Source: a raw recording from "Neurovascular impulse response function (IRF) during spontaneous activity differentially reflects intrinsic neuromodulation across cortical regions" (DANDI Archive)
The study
The authors image the dorsal cortex of awake, head-fixed mice through cranial windows during spontaneous activity, tracking pupil, whisking and body movement, and ask whether the coupling between neuronal activity and haemodynamics depends on neuromodulators.

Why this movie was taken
It is one of many resting-state recordings collected to relate the three signals across cortex and arousal levels; it was not chosen for its content. Female Thy1-jRGECO1a mouse with EEG electrodes, no stimulus. Both hemispheres, anterior up (the picture may be rotated or mirrored). Left: population neuronal calcium (jRGECO1a). Middle: norepinephrine (GRAB-NE). Right: total haemoglobin (blood volume, from reflectance). Same field in each; brighter is above, darker below each pixel's clip median, so constant signal is removed. Outside the exposed cortex is black. Clip 0-54 s, 181 frames, 0.3 s apart; middle and right panels have real samples every 0.6 s with one interpolated between. Ranges: calcium -5.8 to +8.7% dF/F, GRAB -3.6 to +3.0% dF/F, haemoglobin ±2.0 uM. Pupil 22-27% of eye diameter (recording median 25). Fluorescence was corrected for haemoglobin absorption, but vessel artefacts can remain; motion and bleaching are uncorrected. Single cells are not resolved; spatial scale not recorded.

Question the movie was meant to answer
How do calcium, norepinephrine and blood volume vary over space and time at rest, and how, if at all, are they related?

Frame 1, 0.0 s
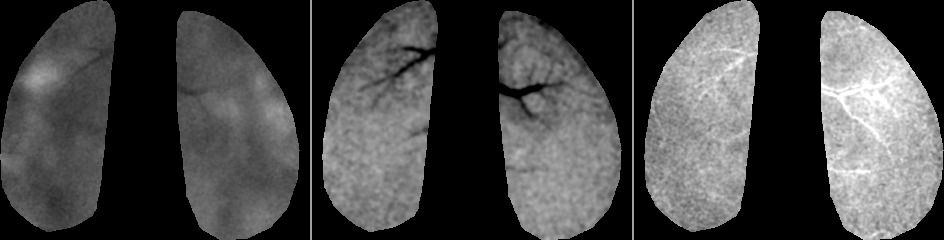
The system is the dorsal cortex of an awake mouse. Thy1-driven jRGECO1a reports calcium in populations of excitatory, mainly pyramidal, neurons, and GRAB-NE reports norepinephrine, which the cortex receives from locus coeruleus axons. Total haemoglobin reports blood volume. In other work, local activity dilates arterioles within a second or two, while norepinephrine tracks arousal and can constrict vessels as well as alter neuronal firing. The recording asks whether these signals vary together at rest.

At this moment, neuronal activity is low and patchy. Most of the cortex sits slightly below its median calcium, while a focus in the anterolateral cortex of one hemisphere and weaker lateral patches in the other are more active, probably in sensorimotor areas. Blood volume is modestly raised across much of both hemispheres, most strongly along branching surface vessels of one hemisphere, which are probably dilated pial arteries. This widespread rise does not match the calcium foci, so it may follow earlier activity or a global drive; one frame cannot tell.

Norepinephrine is near or slightly above its median over posterior cortex and lower anteriorly. The sharp GRAB-NE losses follow large vessels, several of them rich in haemoglobin, so they probably reflect residual absorption or movement rather than local transmitter depletion.

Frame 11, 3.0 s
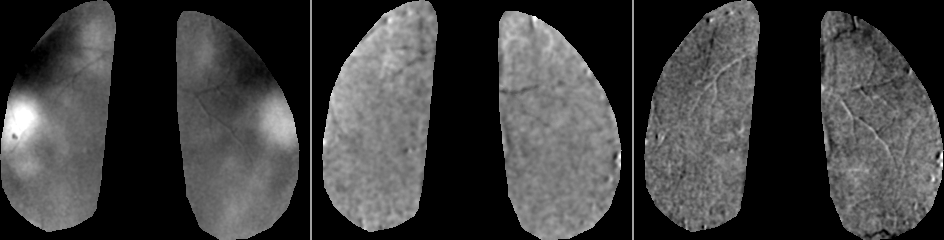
Excitatory populations in lateral cortex of both hemispheres become strongly active together, while anterolateral cortex falls well below its median calcium. One side's focus brightens by 1.8 s, the other joins by 2.4 s, and both are intense by 3.0 s, replacing the earlier patchy pattern. Their near-symmetry suggests shared sensory, thalamic or callosal drive. They probably lie in whisker or other somatosensory cortex, so whisking or movement could be the source. The anterior dip may reflect withdrawn excitation or local inhibition.

Blood volume dips at 0.6 s, partly recovers, then declines across both hemispheres as the foci build. No clear local haemoglobin rise accompanies them yet, as expected if dilation lags firing. The abrupt light-dark vessel edges at 3.0 s suggest brain movement, so vessel diameters cannot be read there.

GRAB-NE alternates by about 1% over the whole cortex, low at 0.6 and 1.8 s and high at 1.2 and 2.4 s, without matching the calcium foci. Reversals within 0.6 s are fast for diffuse release and clearance of norepinephrine, so much of this is probably optical. The vessel-linked losses fade as haemoglobin falls, which supports residual absorption.

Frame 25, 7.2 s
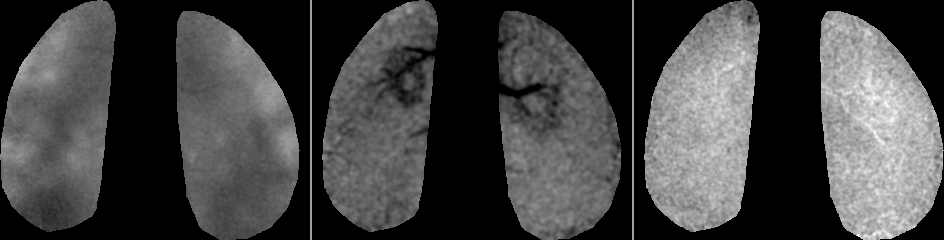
Activity passes between cortical areas in brief bouts rather than persisting in one network. The paired lateral foci collapse by 3.6 s, anterolateral populations in both hemispheres activate by 4.5 s, and by 5.7 s strong firing returns mainly to the lateral cortex of one hemisphere, again with an anterolateral dip. By 7.2 s only weak patches remain. This alternation suggests competing sensorimotor networks, perhaps with inhibition between them.

Blood volume rises broadly by 4.2 s, is low again at 5.4-6.0 s and rises once more by 6.6-7.2 s. On top of these swings, lateral cortex holds about 0.4 uM more haemoglobin than the rest at 3.6-4.2 s, within a second of the paired burst, and at 6.6-7.2 s the side that fired alone exceeds the other by a similar amount. That fits local neurovascular coupling. The wider swing implies an added global drive, or a faster pulsation sampled too sparsely.

GRAB-NE falls from 3.6 to 4.2 s as haemoglobin rises, but both are raised at 6.6 s before GRAB-NE drops at 7.2 s. Norepinephrine could be constricting vessels, but the deepest losses trace vessels near the midline. A mutant sensor that cannot bind norepinephrine, recorded in another mouse of this dataset, swings almost as much between samples, so such fast changes need not be transmitter.

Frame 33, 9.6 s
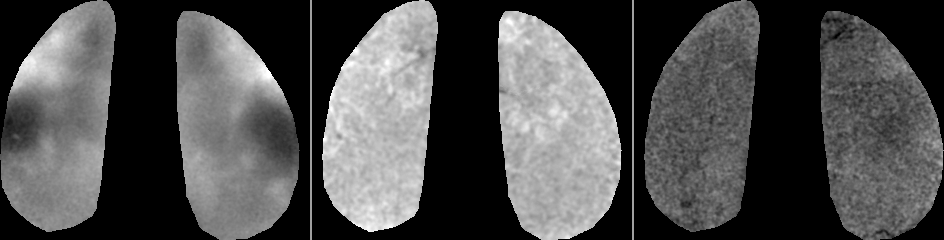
Excitatory populations now show the reverse of the 3.0 s pattern: anterolateral cortex is strongly active in both hemispheres while lateral cortex falls far below its median. Lateral activity first moves between hemispheres, with a strong patch in one at 8.1 s, a brief curved band in posterolateral cortex of the other at 8.4 s, and a lateral-to-anterolateral strip on that second side by 9.0 s. At 9.3 s central cortex falls quiet on both sides, but lateral cortex only on the side that had not just fired; lateral silence becomes paired, with anterolateral firing, at 9.6 s. Such silence suggests synchronized loss of excitatory drive, perhaps a down-state-like pause in low arousal, or active inhibition.

Blood volume falls in steps rather than steadily: it is lower by 7.8-8.4 s, partly recovers at 9.0 s, then reaches a broad trough at 9.6 s. Pial branches stay raised at 8.4 s, after the surrounding tissue has declined. The first fall precedes the paired silence and is far broader, so the silence cannot have started it.

GRAB-NE mirrors these steps, high at 8.4 and 9.6 s and lower at 9.0 s, and the perivascular patches darkest at 7.2 s become locally bright by 9.6 s. That sign reversal favours residual haemodynamic contamination, though diffuse norepinephrine release may contribute.

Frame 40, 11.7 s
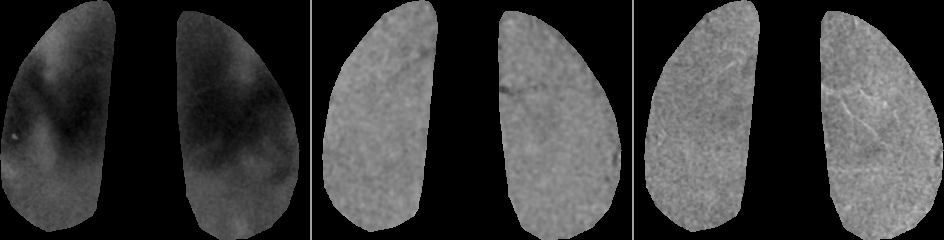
The lateral cortex of both hemispheres swings from deep quiet at 9.6 s to a strong paired burst at 10.8 s. The burst extends forward into anterolateral cortex, which remains active on both sides, so here the two territories fire together while medial and central cortex stay quiet. It fragments by 11.1 s, and by 11.7 s medial and central cortex on both sides drops to very low calcium, with weaker suppression anterolaterally and posteriorly; nearly the whole exposed cortex is below its median. So broad a bilateral fall fits a synchronized loss of excitation, probably a down-state-like pause, though a brain-wide optical change could add to it.

Blood volume climbs by 10.2 s, before the lateral burst, and pial branches stand out by 11.4 s. The burst cannot have started the rise; the anterolateral firing at 9.6 s could have contributed, since that region is slightly richer in haemoglobin at 10.2 s, but the breadth favours a global drive.

GRAB-NE falls by 10.2 s as haemoglobin rises, yet both are raised at 10.8 s, so their opposition is incomplete. The same midline vessels darken in the calcium and GRAB-NE signals at 10.2 s, before pial haemoglobin is clearest, so absorption or movement, not transmitter loss, probably explains those losses.

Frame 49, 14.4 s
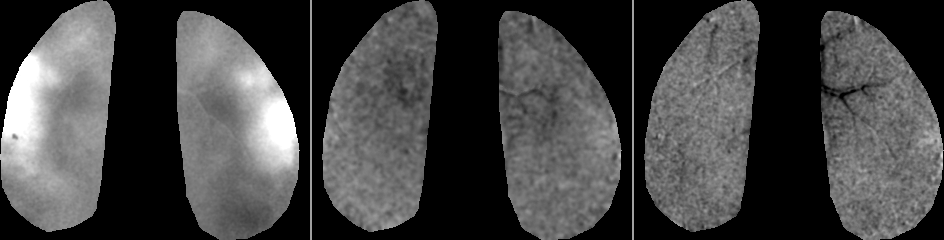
Excitatory populations recover from the broad quiet in stages, ending in the strongest paired lateral activation so far. Central cortex in mainly one hemisphere fires by 13.2 s while lateral and posterior cortex falls deeply quiet. Anterolateral cortex on both sides then activates at 13.8 s, and a much larger bilateral lateral burst follows by 14.4 s. This order suggests recruitment from anterolateral to lateral networks, perhaps with movement. Anterolateral cortex joins the burst almost as strongly, as at 10.8 s, so the two territories can fire together as well as in turn.

Blood volume drops by 12.6 s, roughly a second after the calcium trough, then partly recovers. Midline vessels are strongly haemoglobin-poor by 14.4 s; constriction is possible, but paired light-dark vessel edges at 13.8 s point to brain movement.

GRAB-NE rises to 13.2 s as haemoglobin falls, but drops by 14.4 s without a broad haemoglobin rise. Simple absorption therefore cannot explain every swing; falling norepinephrine or movement may contribute.

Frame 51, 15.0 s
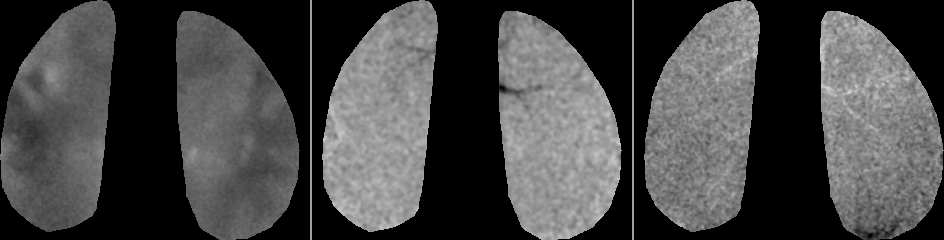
Excitatory populations stop firing together: the large paired lateral burst is gone within 0.3 s, leaving lateral cortex near its median at 14.7 s and below it by 15.0 s. Posteromedial patches on both sides are briefly active at 14.7 s, then fade by 15.0 s, when only small anterolateral patches remain, mainly in one hemisphere. The symmetry fits a shared loss of drive or recruited inhibition. In other work, jRGECO1a in Thy1 lines loses half its signal in 110-180 ms (PMC6181368), so 0.3 s is enough for most of the burst to fade once firing stops, although movement could still exaggerate the drop.

Blood volume rises modestly by 15.0 s, mostly anteriorly and medially, where the haemoglobin-poor vessels of one hemisphere become haemoglobin-rich. It spares the former lateral foci, so local dilation after the burst is not yet evident.

GRAB-NE also rises broadly. This shared rise weakens residual absorption as the sole explanation of tissue-wide swings; norepinephrine release or motion may contribute. The deepening losses along midline vessels still look like absorption or movement.

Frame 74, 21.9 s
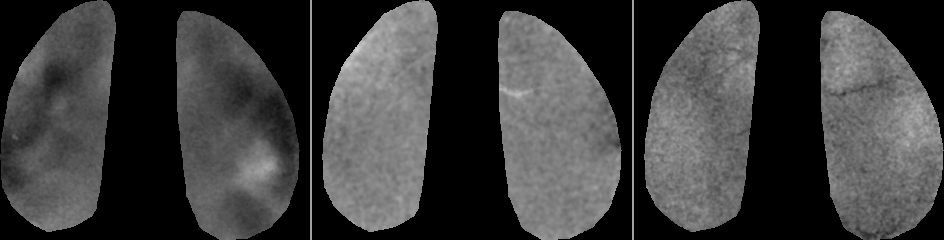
Excitatory populations fire a chain of brief, mostly bilateral bursts, separated by quiet, that come to include frontal cortex. Lateral foci with deep anterolateral quiet at 16.2 s give way at 16.5 s to a very strong burst filling lateral and anterolateral cortex of one hemisphere and, less strongly, the other; by 16.8 s lateral cortex is deeply quiet. Anterolateral cortex fires on both sides at 18.3 s and broad posterolateral cortex at 18.6 s. By 19.5 s anteromedial cortex, probably secondary motor, joins the lateral foci. All fall quiet at 19.8-20.4 s, fire again at 20.7-21.0 s, and leave mainly one posterolateral patch by 21.9 s. The repeated frontal-lateral pairing could accompany movement or whisking.

Blood volume is low at 16.2 s, about two seconds after the 14.4 s burst, so that burst shows no lasting dilation. By 19.8 s, however, haemoglobin in lateral cortex of one hemisphere exceeds the cortical average by about 0.6 uM, half a second after its firing, with a smaller anteromedial rise. The patch is still there at 21.6 s when the rest of the cortex has drained. This is the clearest evidence yet for local neurovascular coupling, probably arteriolar dilation.

GRAB-NE keeps swinging opposite to haemoglobin, high at 19.2 and low at 20.4 s, but almost uniformly, with no matching foci. The bright midline vessel, haemoglobin-poor at 21.6 s, again suggests residual absorption.

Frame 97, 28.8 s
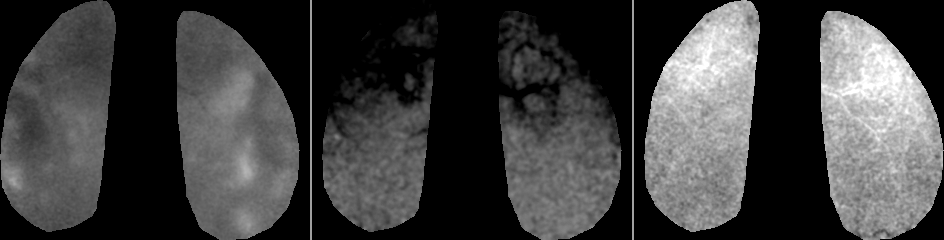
Blood volume surges across both hemispheres, most strongly in anterior cortex and along pial branches, as GRAB-NE collapses there to its lowest level so far. Anterolateral neurons fired repeatedly from 27.3 s and most strongly, on both sides, at 27.9 s; anterolateral haemoglobin is already rising at 28.2 s and by 28.8 s stands about 0.8 uM above the cortical average. A similar paired anterolateral burst at 24.9 s was followed by an anterior haemoglobin rise at 25.2-25.8 s. This suggests neurovascular coupling with arteriolar dilation, while the spread beyond the active areas points to an added global drive. Lateral bursts are less effective: a paired one at 23.7 s and a one-sided one at 26.4 s leave little or no local haemoglobin rise.

GRAB-NE also dips at 22.8-23.4 and 25.8 s, close to haemoglobin peaks, and recovers between. Its latest loss is ragged and vessel-linked, so residual absorption or movement probably dominates. Withdrawal of norepinephrine could relieve vasoconstriction, but GRAB-NE does not visibly fall first. Calcium shows no matching anterior collapse, only modest patches centrally and posterolaterally, mainly in one hemisphere.

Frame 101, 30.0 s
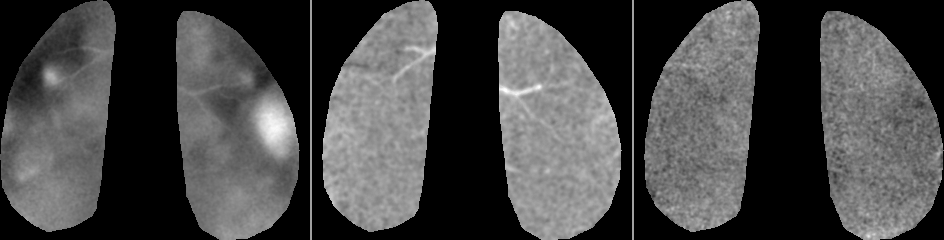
Blood volume drains from both hemispheres, reversing the surge in two steps. At 29.4 s anterior haemoglobin has eased only slightly and a pial branch near the midline stays rich, while posterior blood volume is still rising; by 30.0 s all regions are back near their medians. Arterioles may be reconstricting, but so brief a cortex-wide swing fits a global pressure or vasomotor drive, or movement, better than hyperaemia from local firing alone.

GRAB-NE recovers substantially by 29.4 s, before the tissue has drained, and is above its median by 30.0 s. In this one event the recovery therefore precedes most of the haemoglobin fall, as norepinephrine-driven constriction would predict, and simple absorption fits it poorly. But the lead is a single sample, and midline vessels still flip from dark to bright as their blood signal falls, which residual absorption would produce.

Excitatory populations keep switching independently. Small paired anterolateral foci fire at 29.4 s, anterior cortex falls quiet on both sides at 29.7 s, and an intense lateral burst then appears in only one hemisphere at 30.0 s, so shared drive is not always symmetric. By then the blood has already drained, so this burst cannot have caused it.

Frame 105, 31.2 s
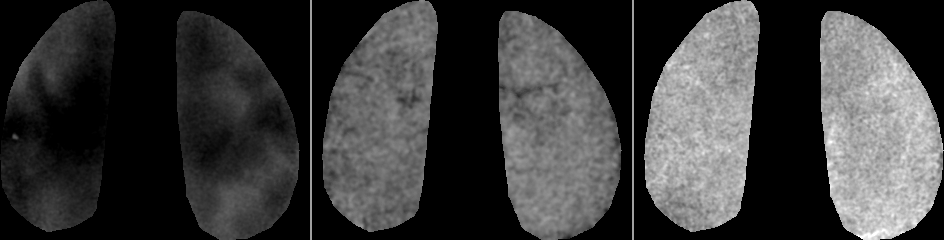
Excitatory populations run from a paired lateral burst into the deepest, broadest quiet of the recent bouts. The burst that looked one-sided at 30.0 s spreads to lateral cortex of the other hemisphere by 30.3 s, so it was a staggered bilateral event rather than evidence of lasting asymmetry; callosal or shared thalamic input could recruit the second side. Lateral firing collapses by 30.6 s, an anterolateral remnant lingers in one hemisphere at 30.9 s, and by 31.2 s calcium is low nearly everywhere, lowest in that hemisphere's medial and central cortex. As at 11.7 s, this suggests a down-state-like pause following a burst.

Blood volume stays low at 30.6 s, when paired vessel edges suggest brain movement, then rises across both hemispheres by 31.2 s. A delay of about a second fits neurovascular coupling, but the uniform spread favours a global drive.

GRAB-NE falls as haemoglobin rises, and its midline vessels flip from bright to dark. Residual absorption therefore remains likely, and may deepen the calcium trough too.

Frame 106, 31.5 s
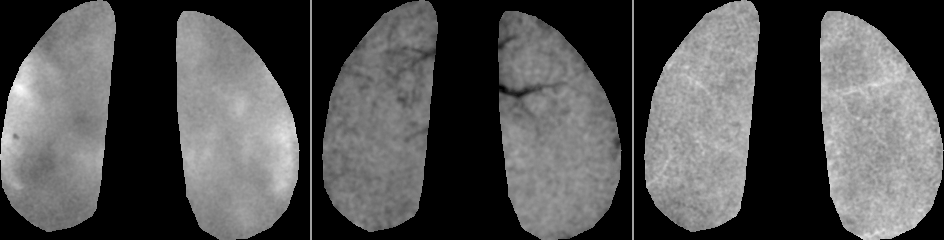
Excitatory populations leave the widespread quiet almost at once and resume firing together. Within 0.3 s calcium rises above its median across both hemispheres, most in lateral cortex on both sides and most intensely at one anterolateral focus. Medial and posterolateral patches in that hemisphere stay weaker. So brief a pause with a bilateral, laterally led recovery resembles a down-to-up transition, probably driven by shared thalamic or callosal input. A fixed spot in lateral cortex changes only about a quarter as much as the tissue around it, which argues against a simple illumination shift, although the speed still allows some movement contribution.

Blood volume and GRAB-NE have no new sample at this instant; what is shown lies midway between 31.2 and 31.8 s. The haemoglobin rise was already present at 31.2 s, before the rebound, so the rebound cannot have caused it. Because calcium recovers while blood volume is still raised, absorption was probably not the main cause of the 31.2 s trough. For the same reason, the apparent vessel detail and GRAB-NE losses here cannot be timed against this burst.

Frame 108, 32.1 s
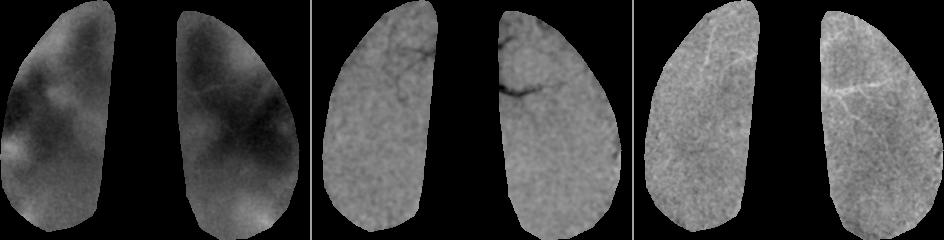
Excitatory populations fall back into quiet, so the 31.5 s rebound was only a brief burst, not the lasting recovery that "down-to-up transition" implied. Lateral firing collapses on both sides by 31.8 s, leaving small posterolateral patches. By 32.1 s calcium is very low in anteromedial cortex and across a central-to-lateral zone of both hemispheres, while anterolateral patches persist bilaterally and a lateral patch brightens in one hemisphere. This paired, regional pattern fits shared loss of drive or recruited inhibition. Such rapid swings could belong to a delta-like rhythm too fast for this sampling to follow, although movement may add to them.

Blood volume changes little in the tissue, but haemoglobin rises along pial branches, especially in one hemisphere, by 31.8 s. Arterial dilation may be following the 31.5 s burst or an earlier drive.

GRAB-NE rises slightly over posterior cortex, without matching the calcium troughs, so norepinephrine withdrawal does not readily explain the silence. Its persistent losses along haemoglobin-rich midline vessels still favour residual absorption.

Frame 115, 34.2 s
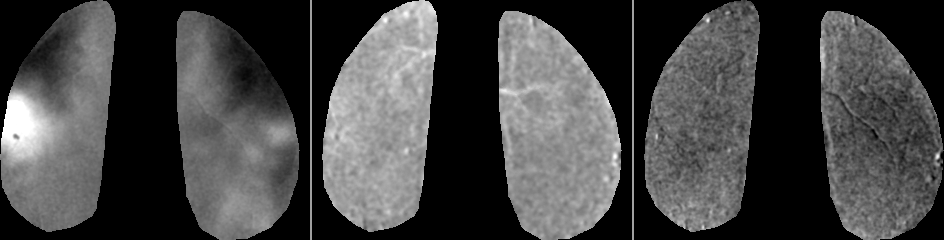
Excitatory populations fire two lateral bursts separated by over a second of lateral quiet. The first, at 32.4 s, is intense, paired across hemispheres and joined by anteromedial cortex. By 32.7 s it collapses to weaker central and medial activity, and by 33.6 s calcium is low broadly, most deeply in lateral cortex. A compact focus in one hemisphere then starts the second burst at 33.9 s and spreads locally by 34.2 s; the other side's lateral cortex is only weakly active, while anterolateral cortex is silent on both. Local recurrent excitation probably amplifies this burst, with weak callosal recruitment. The fixed lateral spot stays nearly constant through both extremes, supporting real calcium swings.

Blood volume falls across both hemispheres by 34.2 s, 1.8 s after the paired burst, so no lasting dilation follows it. Paired light-dark edges along an oblique vessel again suggest movement.

GRAB-NE rises broadly and its midline vessels flip to bright. Norepinephrine-driven constriction is possible, but no lead is resolved and residual absorption fits the vessel reversal.

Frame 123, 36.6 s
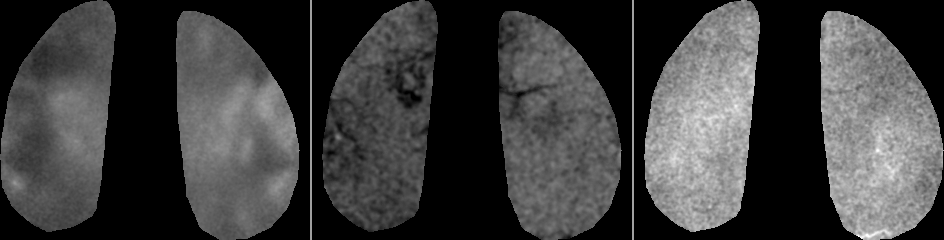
Excitatory populations pass activity around the cortex. The one-sided burst collapses by 34.5 s as the opposite lateral focus brightens, so callosal recruitment may be delayed as well as weak. By 35.1 s lateral cortex is deeply silent on both sides while anterolateral neurons fire weakly, mainly in the hemisphere that burst. Posterolateral foci appear at 35.4 s and broaden at 35.7 s as anterolateral cortex falls quiet. A second intense lateral burst then follows at 36.0 s in the hemisphere that burst before, with only weak lateral firing opposite, and by 36.6 s modest patches remain. This order suggests sequential network recruitment, with inhibition or lost drive behind the silences.

Blood volume starts recovering posteriorly. A posterolateral patch, clear by 36.0 s, stands about 0.4 uM above the cortical average within a second of firing there, and haemoglobin then rises across both hemispheres. The patch fits local neurovascular coupling; the spread still favours an added global drive.

GRAB-NE changes little by 35.4 s, rises at 36.0 s alongside haemoglobin, then falls sharply by 36.6 s, after haemoglobin began rising, so norepinephrine withdrawal probably did not trigger the rise. Midline vessels darken in GRAB-NE without clear local haemoglobin excess, so movement or imperfect correction may contribute.

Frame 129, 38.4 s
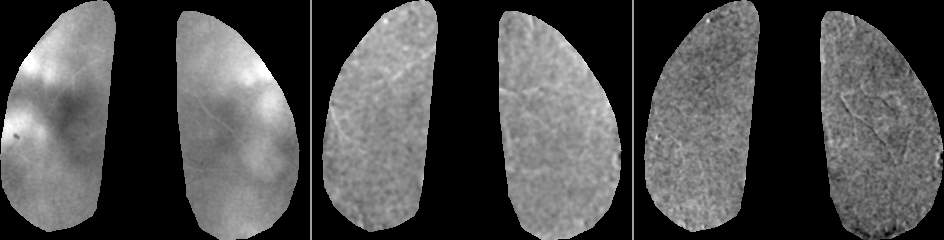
Blood volume peaks along a vascular tree, then drains. Haemoglobin rose first in distal posterolateral branches of one hemisphere, at 36.0-36.6 s, while the medial trunk was still at or below the cortical average; by 37.2 s the whole tree, including the trunk, is rich. In other work on awake mice, dilation spreads from arterioles back to pial arteries, which peak 1.3-2 s after a brief stimulus (PMC7481125), and this order and delay after the posterolateral firing fit that. Drainage into a midline vein could give a similar order, since arteries and veins are not separated here. Tissue and distal branches fade by 37.8 s while the trunk persists; by 38.4 s blood volume is low on both sides, with light-dark trunk edges suggesting movement.

GRAB-NE edges up at 37.2 s despite peak haemoglobin, dips again at 37.8 s as blood drains, then rises broadly by 38.4 s, so neither simple absorption nor norepinephrine-driven constriction follows every step. The trunk is dark in GRAB-NE while haemoglobin-rich and brightens as it empties, so residual absorption probably contributes there.

Excitatory populations stay broadly active, peaking near 37.5 s, then fire laterally in one hemisphere at 38.1 s and in lateral and anterolateral cortex of both by 38.4 s, while central cortex quietens. This staggered burst follows the start of the blood-volume fall, so cannot have triggered it.

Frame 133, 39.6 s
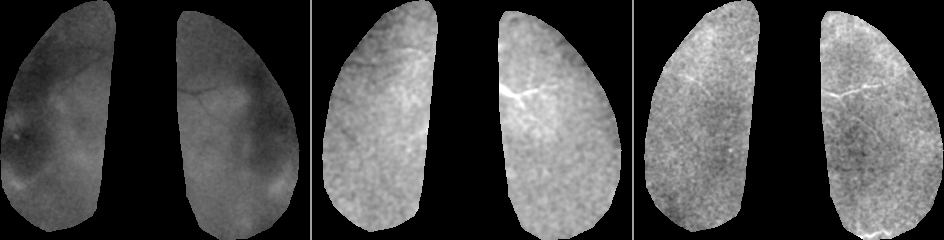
Excitatory populations pass activity from anterolateral to lateral cortex, then quieten. By 38.7 s anterolateral neurons fire intensely on both sides while medial, central and much of lateral cortex fall deeply silent. At 39.0 s a compact lateral focus dominates in one hemisphere, with a weaker counterpart in the other. By 39.3 s calcium is low almost everywhere, and at 39.6 s it is lowest laterally, suggesting recruited inhibition or lost drive.

Blood volume reaches a broad trough at 39.0 s, deepest centrally, then rises by 39.6 s, mainly in anterior and anterolateral cortex. Central cortex lags, so the rise roughly maps the firing about a second earlier, supporting local neurovascular coupling on top of a global swing.

GRAB-NE remains high centrally where haemoglobin is low but falls anterolaterally where it rises, so norepinephrine-related constriction or residual absorption could fit. However, a haemoglobin-rich midline vessel is now bright in GRAB-NE yet dark in calcium; absorption alone would darken both, so overcorrection or movement probably contributes.

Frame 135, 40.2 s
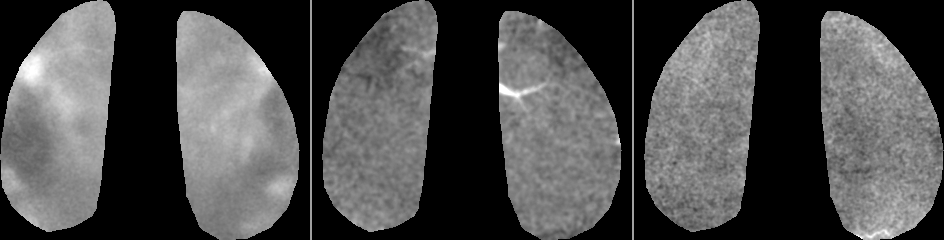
Excitatory populations recover from the quiet in stages, led again by anterolateral cortex. By 39.9 s anterolateral bands fire in both hemispheres while a lateral core on each side stays quiet, deeply so in one. By 40.2 s calcium has risen across nearly all cortex, with an intense anterolateral focus in one hemisphere, weaker activity opposite and posterolateral patches on both sides. Lateral cortex rises least, perhaps because inhibition lingers there. The fixed lateral spot changes far less than the cortex as a whole, so an illumination shift is unlikely to explain the recovery.

Blood volume evens out towards its median: the anterior excess fades, posterior haemoglobin eases slightly, and the midline trunk loses its haemoglobin excess. No hyperaemia matches the new firing, as expected this early.

GRAB-NE falls by about 1% everywhere although haemoglobin is falling too. Residual absorption would push it the other way, so norepinephrine may be declining, or movement or another optical change may be at work. The midline vessel stays bright in GRAB-NE as its haemoglobin signal fades.

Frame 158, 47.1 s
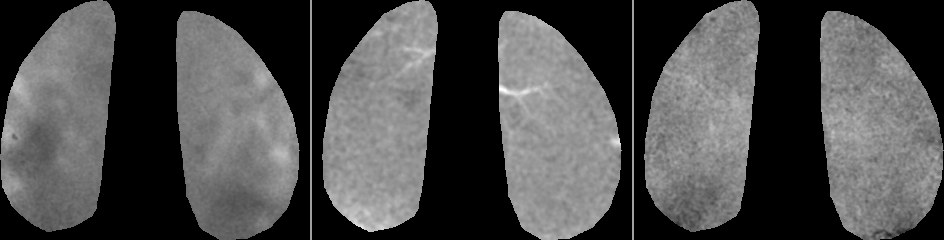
Excitatory populations keep rotating firing among networks. Lateral cortex bursts at 41.4 s, mainly in one hemisphere; paired posterolateral foci follow at 42.6 s. Weak paired lateral foci at 43.8 s grow into a strong bilateral burst at 44.1 s. By 44.7 s those lateral areas are quiet, while central cortex and posterolateral foci are active on both sides. At 45.3 s calcium rises over nearly the whole cortex, most anterolaterally; patches at 45.9 s are strongest in one hemisphere, central cortex brightens again at 46.5 s, and only weak lateral patches remain by 47.1 s. Shared thalamic or callosal input probably pairs these areas unequally.

Blood volume is low at 41.4 s, recovers by 42.6 s, falls by 43.8 s and rises again by 45.0 s. At 45.6 s it is clearest in central cortex, mainly of one hemisphere, about 0.9 s after central firing, which fits local neurovascular coupling. Lateral cortex holds about 0.3 uM more haemoglobin than the rest at 44.4 s, soon after its burst, but the excess had begun earlier.

GRAB-NE peaks broadly at 43.8 s as haemoglobin falls, so norepinephrine-related constriction is possible. However, the midline vessel dims in GRAB-NE when richer in haemoglobin at 42.6 s and brightens when haemoglobin-poor, again suggesting residual absorption.

